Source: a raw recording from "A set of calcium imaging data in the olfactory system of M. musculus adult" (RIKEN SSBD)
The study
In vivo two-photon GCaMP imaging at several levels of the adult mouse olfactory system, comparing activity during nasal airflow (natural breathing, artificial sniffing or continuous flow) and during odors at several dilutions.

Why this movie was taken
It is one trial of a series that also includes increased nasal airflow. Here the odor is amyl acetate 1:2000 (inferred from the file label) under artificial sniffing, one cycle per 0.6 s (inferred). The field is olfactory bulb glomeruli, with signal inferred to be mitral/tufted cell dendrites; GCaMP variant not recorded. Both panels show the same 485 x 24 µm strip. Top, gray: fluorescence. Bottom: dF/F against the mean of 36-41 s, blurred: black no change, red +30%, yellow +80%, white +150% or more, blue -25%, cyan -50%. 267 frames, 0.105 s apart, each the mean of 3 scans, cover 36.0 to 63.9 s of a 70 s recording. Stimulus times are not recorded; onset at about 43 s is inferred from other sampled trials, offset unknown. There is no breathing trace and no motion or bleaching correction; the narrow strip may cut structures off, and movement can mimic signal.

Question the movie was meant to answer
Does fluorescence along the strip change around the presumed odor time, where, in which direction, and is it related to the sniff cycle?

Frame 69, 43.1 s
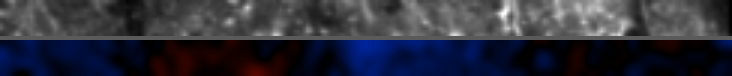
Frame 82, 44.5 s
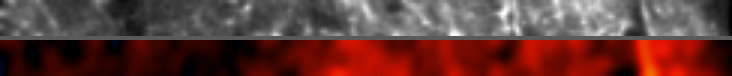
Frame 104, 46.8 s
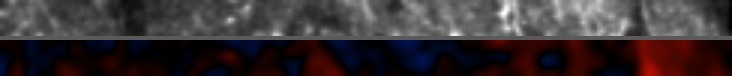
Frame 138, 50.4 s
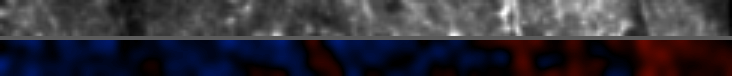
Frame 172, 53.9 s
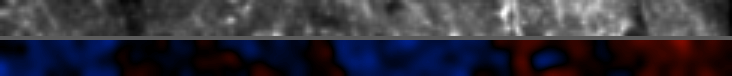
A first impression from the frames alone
Lasting odor excitation appears where the sniff rhythm is weakest. Seen: the region past the gap has almost no 0.6 s rhythm before 43.7 s, then rises to about 22% on a sniff average and stays raised until about 55.8 s. The opposite end and 100 µm stretch pulse with every cycle but show no odor step, and the middle rises for only 2-3 s. The notes report the complementary map, with the same start and end times, in the increased-airflow trial of this strip. Established: sensory neurons can respond to airflow as well as odorants. Inference: airflow sensitivity and amyl acetate sensitivity may be separate properties of receptor channels, or airflow drive may saturate or shunt weak odor input in the rhythmic glomeruli. There is one trial per condition and only a few glomeruli, so chance receptor tuning could give the same map.

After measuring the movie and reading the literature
Odor-excited patch barely follows the sniff rhythm
In one strip of a mouse's olfactory bulb, the patch that amyl acetate excited most lastingly was the one of seven that followed the sniff rhythm least, while pulsing patches rose when airflow was increased; but one pulsing strip also stayed odor-excited, and with one trial of each kind the pattern may be chance receptor tuning.

What is missing comes first. There is one odor trial, one airflow trial, one animal and seven hand-set regions; repeats, other odors and sensory-terminal imaging were not available. The needed statistical test, rhythm against odor response with spatial correlation respected, gives p about 0.06.

What is seen is clear. The patch past the last gap follows the sniff cycle by 0.9% of its fluorescence or less, indistinguishable from noise in this trial and 1.3% in the other, against 6-14% in the five regions between 0 and 325 um. At 43.8 s it brightens, peaks at +47%, decays to about +13%, and falls at 55.6 s. Of the four regions with rhythm of 7% or more, none keeps a raised mean. But the 204-222 um strip, with 6% rhythm, does (+13%), and the middle has a brief bump. So lasting excitation occurs in the least rhythmic region and also in one rhythmic strip: 'where the rhythm is weakest' is too exclusive.

Increased airflow gives nearly the reverse map: +29 to +62% in the five rhythmic regions, 0 and +7% in the two quiet ones. Rhythm predicts airflow response (rho +0.93; no spatial shift matches it by column). This is the firmest result.

Could processing make the pattern? Averaging over strip height does not: small blocks are equally quiet past the gap. The three-scan frame mean (0.105 s) affects all regions alike. Movement and offset scaling do not account for it; focus was not controlled. The narrow strip does limit which glomeruli are counted. Slow calcium is not the reason: the quiet patch decays in 0.23 s, faster than three rhythmic ones after the airflow step.

On cause, simple output saturation is disfavoured, because rhythmic patches reach +55 to +105% under more airflow. Local inhibition stays open; rhythm dips at 96-195 um during odor. Slow baseline decline in two rhythmic regions could hide a small odor rise. Independent airflow and odor tuning of adjacent patches is enough, but receptor identity and mechanosensation were not tested. A possible odor phase shift of 14 degrees at 150-195 um is only a lead.

The nearest opened paper, PMC3027679, already reports that airflow sensitivity and flow-dependent odor responses do not systematically coincide in rat mitral/tufted cells; PMC7073388 shows rhythm varying apart from odor response. The probable source paper could not be opened and, by the file label, likely plots these trials. What remains is one clear spatial example of a known kind.

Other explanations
1. Airflow drive saturates rhythmic glomeruli and hides odor input. Against: these regions reach +55 to +105% when airflow increases, and at 0-76 um the rhythm stays at 13% during odor. Shunting or local inhibition is not excluded: at 96-140 um rhythm falls from 12% to about 9.5% and at 150-195 um from 7% to 5% during odor. About 8%.
2. A true inverse relation of airflow and odor sensitivity. For: region rho -0.79, -0.66 to -0.89 leaving one out. Against: column null p about 0.06, the rhythmic odor-excited strip, one odor. About 10%.
3. Slow calcium past the gap smooths the pulses away. Tested: offset decay there is 0.23 s, against 0.39-0.57 s in three rhythmic regions after the airflow step, so it is not slower. Caveat: the two offsets are different stimuli, and clearing adds to decay. Within a region, opposed phases cancelling in the average is also excluded: small blocks give 1.2% against a floor of 1.0%. A different depth or cell type without slow calcium remains possible. About 5%.
4. Motion, focus or bleaching: under 2%.
5. Rhythmic regions signal odor by timing (an addition, not exclusive). Relative to 0-76 um, phase at 150-195 um moves +14 degrees during odor, and 225-325 um moves -13; in the airflow trial -2 and -6. Only the best of 15 circular window shifts (p about 0.07), so a lead only.

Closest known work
Nearest opened: PMC3027679 (matching passages): rat mitral/tufted units under controlled nasal flow. Same: deodorized airflow entrains many cells, and cells whose odor response changed with flow 'were not systematically' those whose spontaneous activity did. Differs: rat, single units, no side-by-side patches. Left as new here: only one more example, with a spatial map of neighbouring patches in mouse.
PMC6597857 (opened): mouse artificial inhalation imaging; clean-air responses in 22 of 231 superficial tufted and 0 of 89 mitral cells. Same: cell-specific airflow response. Differs: slow inhalations; no link to odor gain in the passages read.
PMC7073388 (opened): homologous medial and lateral glomeruli with similar odor responses but different respiration-locked fluctuation, arising postsynaptically. Same: rhythm strength varies apart from odor response. Differs: TAAR glomeruli, no airflow step.
PMC4179545 (opened): review citing about 50% mechanosensitive sensory neurons in the main epithelium.
PMC7378796 (opened): sniff-locking; cites Iwata 2017.
Iwata et al. 2017 (no PMC id, not opened): probable source.

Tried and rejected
Motion, offset scaling, bleaching, duplicate frames and saturation as causes of the map. Output saturation in rhythmic regions. Slow calcium and within-region phase cancellation past the gap. Column p values near 1e-14: pseudoreplication, replaced by the spatial null. Results against my reading or weaker than first stated: rhythm-odor null p about 0.06; rhythmic odor-excited strip; quiet patch is not wholly airflow-blind, +7% and 1.3% rhythm in the airflow trial; a 2.3% rhythm appears there during odor (off-frequency max 1.7%), so odor does make it weakly rhythmic; the phase shift is no better than 1 of 15 window shifts and is matched by an opposite shift in the middle; fluorescence of 0-76 and 225-325 um was already falling before odor (8-13% per 10 s), which could hide a small odor rise.

